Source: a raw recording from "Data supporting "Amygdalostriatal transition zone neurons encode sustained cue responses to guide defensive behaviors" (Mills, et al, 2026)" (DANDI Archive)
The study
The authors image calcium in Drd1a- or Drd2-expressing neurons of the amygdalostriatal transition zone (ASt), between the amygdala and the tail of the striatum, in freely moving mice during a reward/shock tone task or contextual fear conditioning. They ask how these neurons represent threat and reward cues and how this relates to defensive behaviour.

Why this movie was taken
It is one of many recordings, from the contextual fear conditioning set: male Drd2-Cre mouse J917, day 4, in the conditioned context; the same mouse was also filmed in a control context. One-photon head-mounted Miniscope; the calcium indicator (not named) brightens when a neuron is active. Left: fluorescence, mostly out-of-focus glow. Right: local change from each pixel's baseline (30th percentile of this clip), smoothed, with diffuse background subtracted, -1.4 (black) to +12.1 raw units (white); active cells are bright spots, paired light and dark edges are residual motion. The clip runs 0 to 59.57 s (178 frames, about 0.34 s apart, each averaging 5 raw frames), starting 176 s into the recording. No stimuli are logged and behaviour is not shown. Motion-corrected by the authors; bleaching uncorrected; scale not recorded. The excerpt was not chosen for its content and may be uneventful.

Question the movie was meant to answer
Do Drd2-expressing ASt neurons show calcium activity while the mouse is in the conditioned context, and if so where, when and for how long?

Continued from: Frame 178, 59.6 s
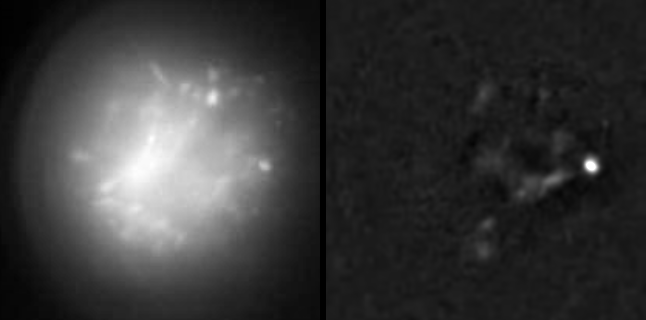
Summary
Drd2-expressing ASt neurons are probably mostly GABAergic spiny projection neurons, which in striatum generally fire sparsely and need convergent excitation. In other work, D2-containing ASt spiny neurons are an enkephalin source, with strong auditory thalamic drive onto ASt neurons (PMC13684785, preprint). Spikes admit calcium and brighten the indicator; clearance then dims it.

Here, a few cells fired in staggered bursts against a mostly quiet population. Short bursts passed between neurons from 0 to 10 s. One soma then switched on near 10.8 s, crested near 14 s and faded by about 33 s. Other somata overlapped with it around 13 to 16 s, and further bursts came at 18.2 and 21.5 to 23 s. Activity fell close to rest by 33.3 s, resumed at 35 to 39 s and continued weakly near 42 s. A strong burst followed at 46.4 s, then near rest at 51.8 s and another run from 52 s.

Most later bursts came from cells that had already fired, including the bright soma at 59.6 s, which is very probably the one of 10.8 s. Many streaks were probably tissue shift, but the band beside that soma appeared only with its two bursts.

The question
This movie answers the question. It clearly shows calcium activity in Drd2-expressing neurons in the conditioned context: compact somata at scattered sites across the labelled field, brightening in the raw fluorescence too. Activity recurred through the minute, with near-rest at 33.3 and 51.8 s. Most signals lasted one to several seconds and one about 20 s, but these are calcium durations, not spike durations. The last event is cut off by the clip's end. Elongated signals cannot be securely assigned to cells, and "where" means relative positions only.

It does not show that the context drove the activity. In a one-minute clip of the same mouse in the control context, six of the compact sites, including the first soma, were also active, and the total bright area was similar. One minute each, without behaviour, cannot exclude a context effect.

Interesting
1. A small subset is recruited repeatedly. One soma fired at 1, 3.7, 23, 37 and 57 s; its neighbour about nine times (2.4 to 56 s); another at 6.4, 36 and 53.5 s, and weakly at 31.6 s; the second soma at 14 and 46 s. Positions agree to within a pixel or two, so recurrence is fairly sure; whether it exceeds chance is not. Test by extracting cells across both contexts and days and comparing recurrence with shuffled events.

2. Decay is characteristic of the cell. The most repetitive soma always cleared with a time constant of about 0.6 to 1 s, in both contexts; the first soma with about 6 s here and 4.5 to 5.5 s in the control context. Weak marginal signals were also slow, so signal size does not explain it. Fairly sure of the difference, unsure of the cause: calcium buffering, indicator expression, a minority cell type or waning spike trains. Test with slice recordings of spikes and calcium in identified cells.

3. The marginal signals come from at least three places along a line: an outer one decaying from 0 s, an inner one at 5 to 12 and 37 to 42 s, and one between them at 14.5 s. Their separate timing suggests neighbouring somata more than one process, with moderate confidence. Test with two-photon imaging and sparse labelling.

